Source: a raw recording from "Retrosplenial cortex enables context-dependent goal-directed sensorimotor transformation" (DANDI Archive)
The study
Thirsty head-fixed mice learn to lick for water within 1 s of a brief single-whisker deflection, but only during one of two background noises. The authors ask how context changes cortical activity from sensation to movement.

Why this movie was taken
One of many sessions collected to image left dorsal cortex while a blue laser is aimed at one site per trial to excite inhibitory neurons (VGAT-ChR2 line inferred). Widefield jRGECO1a through the skull; brighter means more population calcium, but blood volume also alters brightness, uncorrected. A bright spot under the laser is a light artefact. Single cells are not resolved. dF/F, grey scale -3.4% to +7.7%; 27.8 µm pixels. Anterior right, lateral up, midline at bottom; top right is outside the brain. 0.1 s per frame (5 raw averaged), 0-19.9 s; four 5 s trials joined, so the picture jumps at 5, 10 and 15 s. Pink noise (whisker rewarded). Laser (x,y % from top left): 1-2 s (16,60), no stimulus, lick ~1.4 s, no water; 6-7 s (38,17), no stimulus, no lick; 11-12 s (27,17), whisker at 11 s, lick ~11.4 s, water; 16-17 s (49,31), whisker at 16 s, lick ~16.4 s, water. Approximate atlas: whisker S1 (36,42), S2 (34,26); auditory (26,18); tongue/jaw S1 (61,41), M1 (74,52); anterolateral motor (80,66); whisker motor (70,81); retrosplenial (43,90).

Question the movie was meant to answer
Does cortical brightness change around laser, whisker deflection and licking, where and when, and does it differ between trials?

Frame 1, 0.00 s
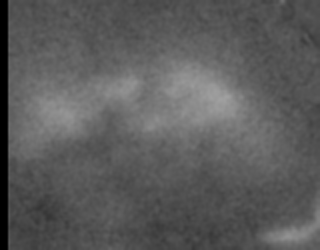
The left dorsal cortex of this waiting, thirsty mouse is already unevenly active one second before the laser. jRGECO1a brightness is modestly raised in orofacial somatosensory cortex (around tongue/jaw S1), in a smaller patch near whisker S1/S2, and in posterior cortex, probably visual areas. Medial and retrosplenial cortex sit nearer baseline. This pattern could reflect spontaneous activity, small face or whisker movements, or arousal; slow blood-volume changes could also contribute. The curved bright band at the anterior midline is more likely vessel or tissue edge than a cortical area.

Each pixel pools calcium from many neurons and their processes, so the map reports populations. Normally a whisker deflection reaches S1 and S2 through brainstem and thalamus, then spreads to whisker motor cortex. Licking engages tongue/jaw sensory and motor cortex and anterolateral motor cortex, with feedback from the moving tongue. Pink noise tells this mouse that whisker deflection now predicts water.

The laser should drive channelrhodopsin-expressing GABAergic neurons, which silence nearby pyramidal cells. The first trial targets posterior cortex with no whisker stimulus, so it can show what the laser and an unrewarded lick do without whisker input. The existing patches mean later changes must be judged against a moving baseline.

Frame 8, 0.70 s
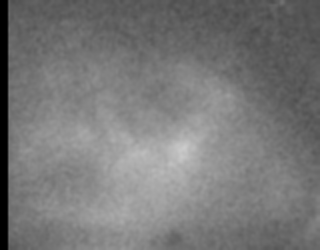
Medial and central cortex becomes active abruptly, about 0.3 s before the laser and with no whisker stimulus, so this is spontaneous or movement-related activity. The lateral orofacial and whisker patches first strengthen slightly over 0.2 s, then fade to a weak, diffuse signal by 0.4-0.6 s. Within the next 0.1 s, brightness rises broadly across medial parietal and posterior cortex and peaks medial to tongue/jaw S1, probably in limb or trunk sensorimotor cortex. Cortex between whisker and tongue/jaw S1 stays comparatively dim.

A limb or postural movement, with its sensory feedback and a rise in arousal, would fit this pattern; in other mice, spontaneous movements engage much of dorsal cortex. The rise is too quick for blood volume alone to be likely, but brain motion could contribute: the anterior midline band nearly disappears at the same moment, favouring a vessel or tissue edge. The laser will therefore arrive on an already active cortex.

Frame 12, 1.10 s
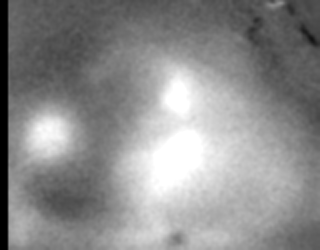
Limb and orofacial sensorimotor cortex become strongly active around laser onset, 0.3-0.4 s before the scored lick. The medial patch, probably limb S1/M1, persists until 0.9 s, surges in the 1.0 s frame and exceeds the display limit by 1.1 s. A second focus follows just posterior to tongue/jaw S1, and frontal motor cortex rises more diffusely. Whisker S1 stays comparatively dim, as expected without a deflection. This fits limb and face movement, with sensory feedback, leading into the lick; reaction to visible laser light or network effects of the laser could add to it. Sharp dark edges outside the brain suggest movement too, so some signal may be motion.

The round posterior spot is probably largely laser artefact, but a faint patch there at 0.8-0.9 s suggests some earlier cortical activity. Cortex just medial to it darkens, possibly from reduced firing through recruited inhibition. The spot itself cannot show whether pyramidal cells beneath it are silenced.

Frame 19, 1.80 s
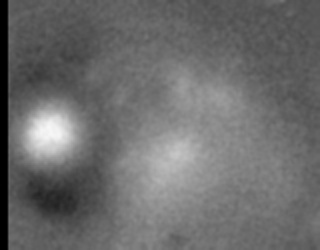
Limb and orofacial cortex quieten at different times around the scored lick. The medial, probably limb, focus is already shrinking at 1.2 s, while the focus beside tongue/jaw S1 is largest then and outlasts it, still visible at 1.4 s. The orofacial peak therefore precedes the scored lick, which fits jaw opening or tongue protrusion before spout contact. No renewed orofacial surge follows, as might be expected if unrewarded licking stopped early. The medial focus instead rebounds by 1.6 s and partly fades by 1.8 s, perhaps with a second limb or postural adjustment. The dark edges outside the brain vanish by 1.6 s, suggesting that movement eased, and frontal motor cortex dims too. Indicator decay probably smooths these declines.

Cortex medial to the laser stays dark and deepens even as movement-related activity subsides, and cortex lateral to it, dimmer since light onset, darkens slightly further by 1.8 s. This strengthens the case for laser-recruited inhibition, although late darkening could include increased blood volume.

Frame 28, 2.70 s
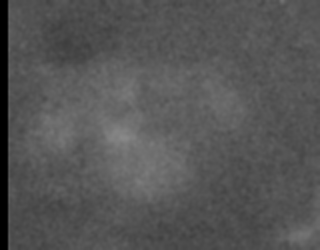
Cortex beside the laser recovers quickly once the light dims. The medial dark area is still deep at 2.0 s but nearly gone by 2.1 s, when the laser spot has faded. Increased blood volume would normally clear more slowly, so this favours release from laser-recruited inhibition, although a light-locked imaging effect remains possible. Posterior cortex is slightly bright by 2.2 s, including at the former laser site, from resumed ongoing activity or weak rebound. A small posterolateral dark area near auditory cortex outlasts the laser, so slower network or vascular effects may contribute there.

Medial, probably limb, sensorimotor cortex surges again at 2.0 s, before the dark area recovers, so rebound from the laser is an unlikely trigger. Another limb or postural movement fits better. Its signal falls between 2.1 and 2.4 s, leaving weak activity in parietal, whisker and orofacial cortex that is nearly gone by 2.7 s. Orofacial cortex never regains its pre-lick peak, consistent with no sustained licking.

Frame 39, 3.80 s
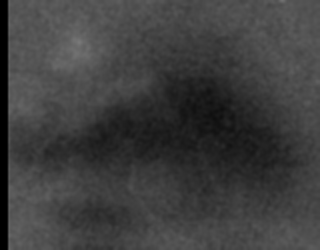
Sensorimotor cortex drops abruptly below baseline at 3.8 s, without laser or whisker stimulus. Before that, medial and posterior cortex quieten from 2.9 s, while whisker and orofacial cortex stay modestly active until about 3.4 s, perhaps with small face movements. After a nearly even map at 3.6 s, a dark band appears within 0.2 s from posterior cortex, past the medial side of whisker S1, to tongue/jaw S1 and frontal motor cortex. These areas are strongly interconnected, so a shared pause in firing, as occurs in quiet wakefulness in other mice, is plausible. Blood volume alone would rarely change this fast; motion cannot be excluded.

Cortex near auditory areas, dark since the laser, has instead recovered and brightened slightly, so the drop is not brain-wide.

Posterior cortex around the former laser site also darkens at 3.1 s and shifts from frame to frame. Darkening there is therefore not proof of laser-recruited inhibition; the rapid recovery at light-off remains the better evidence.

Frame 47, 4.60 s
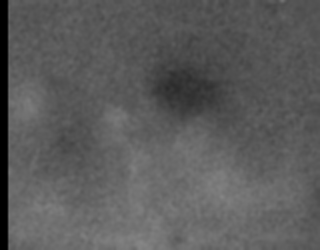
The shared pause in sensorimotor cortex ends region by region, with orofacial cortex staying quiet longest. Posterior cortex recovers within 0.1-0.3 s and is modestly active by 4.2 s, and medial parietal cortex follows. Medial, probably limb, sensorimotor cortex briefly darkens again at 4.1 s before recovering. Frontal motor cortex stays low until 4.5 s and is near baseline by 4.6 s. The remaining dark focus lies just posterior and lateral to tongue/jaw S1, close to the area active before the lick, so those neurons probably now get little drive from a still jaw and tongue.

A small patch between whisker and tongue/jaw S1 stands out from the surrounding dark cortex from 3.9 to 4.3 s, perhaps from input from the lip, nose or anterior whiskers.

With no stimulus or laser, this staggered recovery fits spontaneous shifts in cortical state. It argues against a uniform brightness artefact, though slower vascular change could help sustain the orofacial focus.

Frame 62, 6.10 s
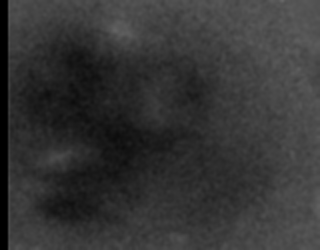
Whisker somatosensory cortex becomes active before the second laser pulse, then fades, and much of dorsal cortex falls below baseline around laser onset. The first trial ends with orofacial cortex still quiet; the new trial, a separate moment, begins nearly even. By 5.4 s activity rises around whisker S1, extends toward S2 and peaks at 5.6 s, about 4.5% above baseline, when a weaker focus appears near tongue/jaw S1. With no deflection, self-generated whisker and face movement is a likely source. By 5.8 s the orofacial focus has faded and activity lies in whisker S1 and just anteromedial to it. Whisker S1 is already declining at 5.8-5.9 s, so this fall starts before the light.

At 6.1 s posterior, parietal and somatosensory cortex are all dark, too quickly for blood volume alone. Inhibition recruited beside S2 could contribute, and lost drive could spread it, but the darkest areas include distant posteromedial cortex. A spontaneous pause like that at 3.8 s could therefore add to it. The faint lateral spot is probably laser light. A small posterior streak appears with the light, near the first trial's target rather than the current one, so it could be stray light or a visual response to the laser.

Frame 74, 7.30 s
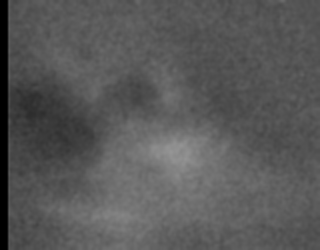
Whisker and neighbouring somatosensory cortex is strongly suppressed while the laser is on, then released when it ends. The pause at 6.1 s first lifts at 6.2 s, with weak activity just anterior to whisker S1, so it was probably a separate event. From 6.3 s darkening concentrates in whisker S1, S2 and cortex toward tongue/jaw S1, and whisker S1 reaches the display floor by 6.6 s. Laser-recruited GABAergic neurons probably silence pyramidal cells near the spot; in other VGAT-ChR2 mice, lost excitation spreads silencing beyond the light [PMC6892606]. Indicator decay could make its onset gradual. At 7.0 s darkness abruptly takes in posterior and retrosplenial cortex too, then lifts sharply by 7.1 s as the laser spot fades. So broad and brief a step suggests another shared pause on top of local suppression. Such rapid recovery argues against blood volume, though a light-locked effect remains possible.

Posterior cortex around the light-locked streak instead brightens at 6.2 s and fades by 6.9 s, perhaps a visual response to the laser or renewed activity.

By 7.3 s medial, probably limb, sensorimotor cortex is active while whisker S1 keeps a small dim core. Network rebound or limb movement could explain this; no lick was scored.

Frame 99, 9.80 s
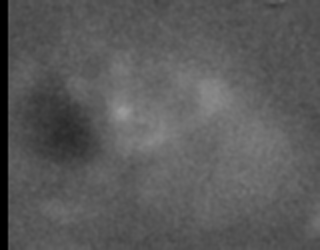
Cortical areas swing rapidly between bouts of activity and silence after the laser has ended, with no whisker stimulus. Posterior cortex drops alone at 7.6 s, nearly 3% below baseline, and recovers by 7.7 s. By then the medial, probably limb, focus has weakened and a small patch in whisker S1 replaces its dim core, showing that this cortex has recovered. By 8.1 s strong activity spans cortex from anterior whisker S1 to tongue/jaw S1, extending weakly into frontal motor cortex, and posterior cortex rises with it. At 8.6 s orofacial and frontal cortex are dark while posterior, probably visual, cortex stays bright. Orofacial cortex is active again at 8.7-8.8 s, dips at 8.9 s and returns at 9.0 s as posterior cortex turns dark.

Reversals within 0.1-0.2 s point to changing population firing rather than blood volume, although motion may contribute. Tongue/jaw S1 and frontal motor cortex probably share drive from face or jaw movements; brain-state shifts could also produce this brief alternation. Unlike the pause at 3.8 s, posterior cortex is out of phase.

The swings then weaken: 9.4 s shows a dark spot anterior to whisker S1, and 9.8 s modest whisker and orofacial activity with posterior cortex dark again.

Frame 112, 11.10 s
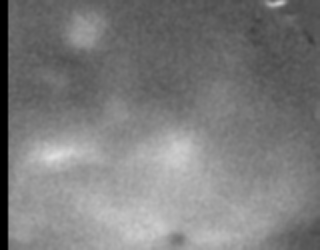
Medial and posterior cortex becomes broadly active by 11.1 s, just after the whisker deflection and laser onset and about 0.3 s before the lick. A similar burst, strongest in probable limb cortex, ends the previous trial at 9.9 s with no stimulus or light, so neither is required. As this new trial opens, separate foci in tongue/jaw S1 and posterior cortex fade or spread. By 10.9 s strong activity spans cortex from anterior whisker S1 to tongue/jaw S1. It precedes the deflection, so self-generated face or whisker movement is likely.

In the deflection frame, 11.0 s, that activity collapses while a small focus stands out in whisker S1. A deflection response is plausible: deflections in another session of this mouse brought a similar focus, and orofacial cortex is briefly suppressed after deflection in a delayed-licking task [PMC8285666]. Similar foci also flicker without stimulus, so one trial cannot settle it. By 11.1 s whisker S1 keeps only a weak patch, perhaps curtailed by laser-recruited inhibition.

The medial activity reaches retrosplenial and whisker motor cortex; movement or arousal could explain it, alongside whisker-evoked drive. The posterior streak returns with the light, suggesting stray light or a visual response to it. Sharp edges outside the brain suggest motion contributes.

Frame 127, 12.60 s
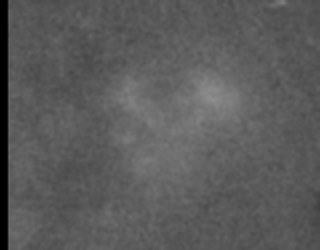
Sensorimotor and frontal cortex becomes strongly active with the rewarded lick, while whisker cortex is suppressed. Probable limb and retrosplenial cortex peak first, at 11.2 s; by 11.4 s activity spans tongue/jaw S1, the limb area and frontal and whisker motor cortex. Tongue/jaw S1 stays strong until 11.8 s, about 0.4 s past the scored lick against 0.1 s after the unrewarded one, consistent with continued licking for water and tongue feedback. The bout itself is no stronger and lasts about as long, 0.5-0.6 s, so its timing differs most. Sharp edges outside the brain, clearest at 11.6 s, suggest that motion adds some signal.

Whisker S1/S2 is dark at 11.5-11.9 s, probably because laser-recruited inhibition spreads from the nearby target. The mouse still licks, so an early whisker signal may have escaped, or other pathways sufficed.

By 12.1 s the light has dimmed, whisker cortex has largely recovered and frontal activity has halved, while the limb focus surges to about 6%. Similar surges came near light-off in both earlier trials, so an offset-related response is possible; but this one begins by about 11.9 s, at or just before light-off, so movement remains possible. By 12.6 s weak tongue/jaw and whisker activity remains.

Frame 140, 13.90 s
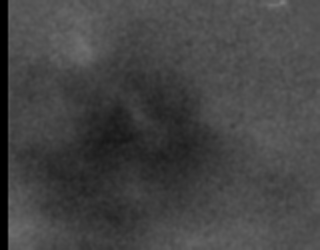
Whisker and orofacial cortex builds up a late bout after the reward, then cortex falls silent region by region from back to front. Separate patches at 12.8 s merge by 13.0 s from whisker S1 to tongue/jaw S1, while retrosplenial cortex darkens. Whisker S1 is strongest at 13.2 s, so it has no lasting suppression from the laser; by 13.5 s its focus lies slightly anteromedial. With no new stimulus, whisking and face movement, perhaps with residual licking, could supply this shifting input. Posterior, probably visual, cortex also joins, peaking at 13.4 s, and frontal motor cortex by 13.5 s.

At 13.6 s posterior cortex alone drops sharply, about 2% below baseline, and recovers within 0.1 s. By 13.7 s whisker, limb and parietal cortex have dropped below baseline, too fast for blood volume alone, though post-lick vascular changes could deepen it. Tongue/jaw S1 and frontal motor cortex hold on, then fade by 13.9 s; a patch near auditory cortex persists. This resembles the pause at 3.8 s, again about 1.8 s after light-off. A spontaneous state change remains likely, but a delayed network effect of the laser cannot be excluded.

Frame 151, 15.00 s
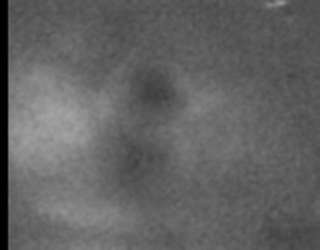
Dorsal cortex alternates between activity and shared silence, with the rewarded trial's deepest pause just before its end. Posterior and medial parietal cortex recover by 14.1 s, darken posteriorly at 14.3 s and brighten again at 14.4 s, while a dark band runs from anterior whisker S1 toward frontal motor cortex. At 14.6 s most of dorsal cortex falls low, with parietal and limb areas at the display floor, then largely recovers by 14.7-14.8 s. At 14.9 s posteromedial and retrosplenial cortex burst into activity, about 4% above baseline, with no stimulus.

This is far too fast for blood volume. Posterior dips at 13.9, 14.3 and 14.6 s are 0.3-0.4 s apart, so neurons may pause together as in the 2-4 Hz network rhythms recorded in somatosensory cortex of awake, sitting mice [PMC9395246], though four dips cannot establish a rhythm. The 14.6 s pause comes 2.6 s after light-off, which weakens the case for a delayed laser effect. A drop this fast also strains indicator decay, so motion or another optical effect may add to it, although cortex just posterior to tongue/jaw S1 stays active, perhaps through face input.

At 15.0 s a new trial begins, with posterior, probably visual, cortex already active.

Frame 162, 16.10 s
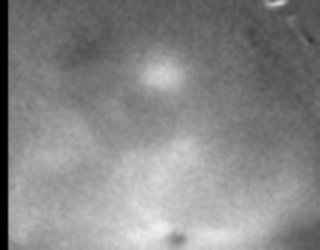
Medial cortex becomes broadly active around whisker deflection and laser onset, about 0.3 s before the lick, but the rise starts before either. Early activity in tongue/jaw S1 nearly fades by 15.4 s, while posterior cortex weakens yet stays active. By 15.7 s a patch covers cortex from whisker S1 to just anterior of it, probably driven by whisker and face movement. At 15.9 s its focus lies nearer tongue/jaw S1, and weaker activity reaches whisker motor and limb cortex.

At 16.0 s a faint focus lies in whisker S1 as orofacial activity dips, a weaker version of the pattern at 11.0 s. It is no brighter than before the deflection, so any response is weak or curtailed by inhibition from the nearby laser. By 16.1 s strong activity spans retrosplenial, medial sensorimotor and whisker motor cortex, while whisker S1 stays comparatively dim. The darkening near auditory cortex could be distant network suppression.

Similar medial activation accompanied both earlier licks, including one without a deflection, but was absent at light onset in the trial without a lick. It also appeared at 9.9 s with no stimulus or light. This favours movement or arousal over the laser alone, with whisker input perhaps adding. Sharp edges outside the brain again suggest some motion.

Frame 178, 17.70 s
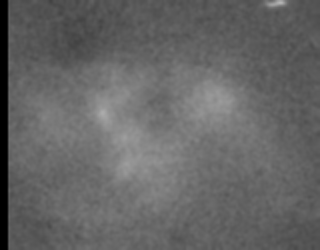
Licking recruits orofacial, frontal and motor cortex while whisker cortex is suppressed, as in the previous rewarded trial. Retrosplenial and probable limb cortex peak first, at 16.2 s, nearly 7% above baseline. By 16.4 s activity arcs from tongue/jaw S1 through frontal to whisker motor cortex, then weakens by 16.9 s, consistent with licking movements and tongue feedback easing. Sharp edges outside the brain fade on a similar schedule, so motion probably adds signal.

Whisker S1 and cortex near auditory areas darken by 16.4 s and stay dark to 16.9 s. Tongue/jaw S1 lies about as close to the laser yet stays active, so strong tongue input may outweigh recruited inhibition there; lick-related suppression of whisker cortex could also contribute.

By 17.2 s, with the light off, whisker S1 has recovered, and the medial, probably limb, focus surges to about 7% before weakening by 17.7 s. A surge now accompanies light-off in all four trials, including the one without a lick. Rebound does follow photoinhibition in other mice [PMC6892606], but the first surge began at 1.9 s, before light-off, and limb cortex also bursts spontaneously, so movement or a reaction to the light remains possible. Weak whisker and tongue/jaw activity remains.

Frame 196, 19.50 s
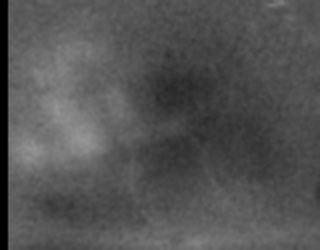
Activity shifts from orofacial to posterior cortex, then sensorimotor cortex falls quiet region by region. Tongue/jaw S1 dips at 17.9 s, strengthens again to about 18.6 s and stays active through 19.1 s, while whisker S1 weakens until 18.3 s and frontal and medial motor cortex is already low by 18.0-18.3 s. This fits feedback from small jaw or tongue movements after the reward better than a new vigorous licking bout. Sharp edges outside the brain at 18.0-18.3 s suggest slight movement.

Posterior, probably visual, cortex grows from a small patch at 18.3 s to a broad area by 19.0 s and holds while the tongue/jaw focus fades at 19.2-19.3 s. Medial, probably limb, cortex is intermittently dark from 18.6 s. At 19.3 s a dark focus appears abruptly in anterior whisker S1, within 0.1 s of weak activity there, and by 19.5 s the drop spans orofacial, limb and frontal motor cortex while weaker posterior activity persists.

The pattern resembles the opposition at 8.6 s, favouring a spontaneous state change. Orofacial darkening lies near the laser target, but more than 2 s after light-off, with intervening activity, direct lingering inhibition is unlikely. Vascular changes may add to it.

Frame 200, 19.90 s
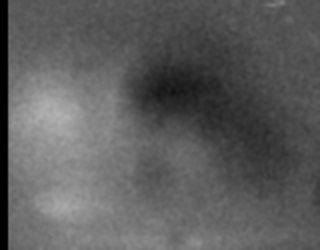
Posterior and orofacial-frontal cortex end the trial swinging in opposition, nearly 3 s after light-off and with no new stimulus. Posterior, probably visual, activity condenses into one patch at 19.6 s and fades by 19.7 s, as a small focus in whisker S1 peaks and posteromedial cortex darkens. By 19.8 s posterior cortex is at its lowest, while the whisker S1 activity spreads anteromedially and the orofacial pause partly lifts. Within the next 0.1 s posterior and posteromedial cortex become broadly active, and the pause deepens again along an arc from anterior whisker S1 past tongue/jaw S1 into frontal motor cortex.

These reversals are too fast for blood volume. They fit populations firing and pausing together, as in the quick swings at 14.1-14.8 s, though 0.1 s sampling cannot define a rhythm. The arc probably reflects strong coupling between orofacial sensory and motor areas. Similar opposition at 8.6 s, without a lick or reward, favours a quiet-state pattern over an aftereffect of reward; motion cannot be excluded.

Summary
The left dorsal cortex never rests at a fixed baseline: jRGECO1a reports populations that turn on and fall silent together within 0.1-0.5 s. In a calcium-insensitive control mouse, regional steps between frames reached only about 1-2%, against 4-5% here, so blood and motion alone are unlikely to make the largest swings. Around each of the three licks (1.0-1.1, 11.1, 16.1 s), medial cortex, including probable limb areas, becomes broadly active, in two trials starting before laser or stimulus; a similar burst at 9.9 s has neither. Orofacial cortex joins around the lick. Tongue/jaw and frontal activity has similar extent with and without water, but continues further past the scored lick with water (to 11.8 s), and retrosplenial cortex is stronger in the rewarded trials (11.2, 16.2 s).

During the laser, cortex near or beside the target darkens (1.1-2.0, 6.3-7.0, 11.5-11.9, 16.4-16.9 s) and recovers within about 0.1-0.3 s of light-off, as expected if excited GABAergic neurons silence pyramidal cells. Probable limb cortex surges near the same time. Shared pauses (3.8, 13.9, 14.6 s) and brief posterior against orofacial-frontal swings (8.4-9.0, 19.5-19.9 s) appear without stimulus, probably reflecting movement and brain state.

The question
Partly answered. Brightness changes around the laser and licking, and differs between trials. Local darkening while the light is on is clearest at 6.6-6.9 s, without whisker stimulus or lick; the broader darkness at 6.1 and 7.0 s may include spontaneous pauses. Medial activation precedes all three licks. Tongue/jaw S1 peaks at about 7% without water and 5-6% with it, each bout lasting 0.4-0.6 s, so reward does not clearly enlarge it.

A whisker response is possible but not isolated: at 11.0 s a small whisker S1 focus appears as orofacial activity collapses, as after deflections in another session of this mouse, but at 16.0 s it is faint, similar foci occur spontaneously, and deflection coincides with the laser. When this mouse licked to a tone in that other session, with light aimed off the imaged cortex, whisker S1 weakened but stayed above baseline; here it fell below, supporting a laser contribution. Four trials, different targets, no laser-free trial, spontaneous activity and possible motion prevent firm causal claims. With one noise only, context cannot be tested.

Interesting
1. Probable limb cortex surges near light-off in all four trials (2.0, 7.3, 12.1, 17.2 s), despite different targets. This could be network rebound, known after photoinhibition [PMC6892606], a reaction to the light ending, or movement; the first surge begins just before light-off, and another session of this mouse shows no consistent surge. Recurrence here: fairly sure; generality and cause: unsure. Test with opsin-negative littermates, masking light, varied pulse durations and limb video.

2. Posterior and orofacial-frontal cortex alternate at 8.4-9.0 and 19.5-19.9 s, while at other times much of the cortex pauses together (14.6 s). The opposition is brief: over longer unstimulated stretches the two are uncorrelated or rise together. Brain state may switch how these networks are coupled. Low confidence in a general pattern. Test with full-rate imaging, haemodynamic and motion correction, electrophysiology, pupil and face video.

3. A narrow posterior streak appears at the same place during the light in the last three trials (6.1, 11.1, 16.1 s), although their targets differ. It could be visual cortex responding to the laser, or stray light. Sure that it is light-locked; unsure of the cause. Test with a masking light, a covered eye and opsin-negative mice.

4. Tongue/jaw S1 stays active at 16.4 s while whisker S1 darkens, though both lie about equally near the laser. Strong tongue input may outweigh inhibition, or licking may suppress whisker cortex. Low confidence from one trial. Test by comparing lick and no-lick trials with and without laser, with local spike recordings.

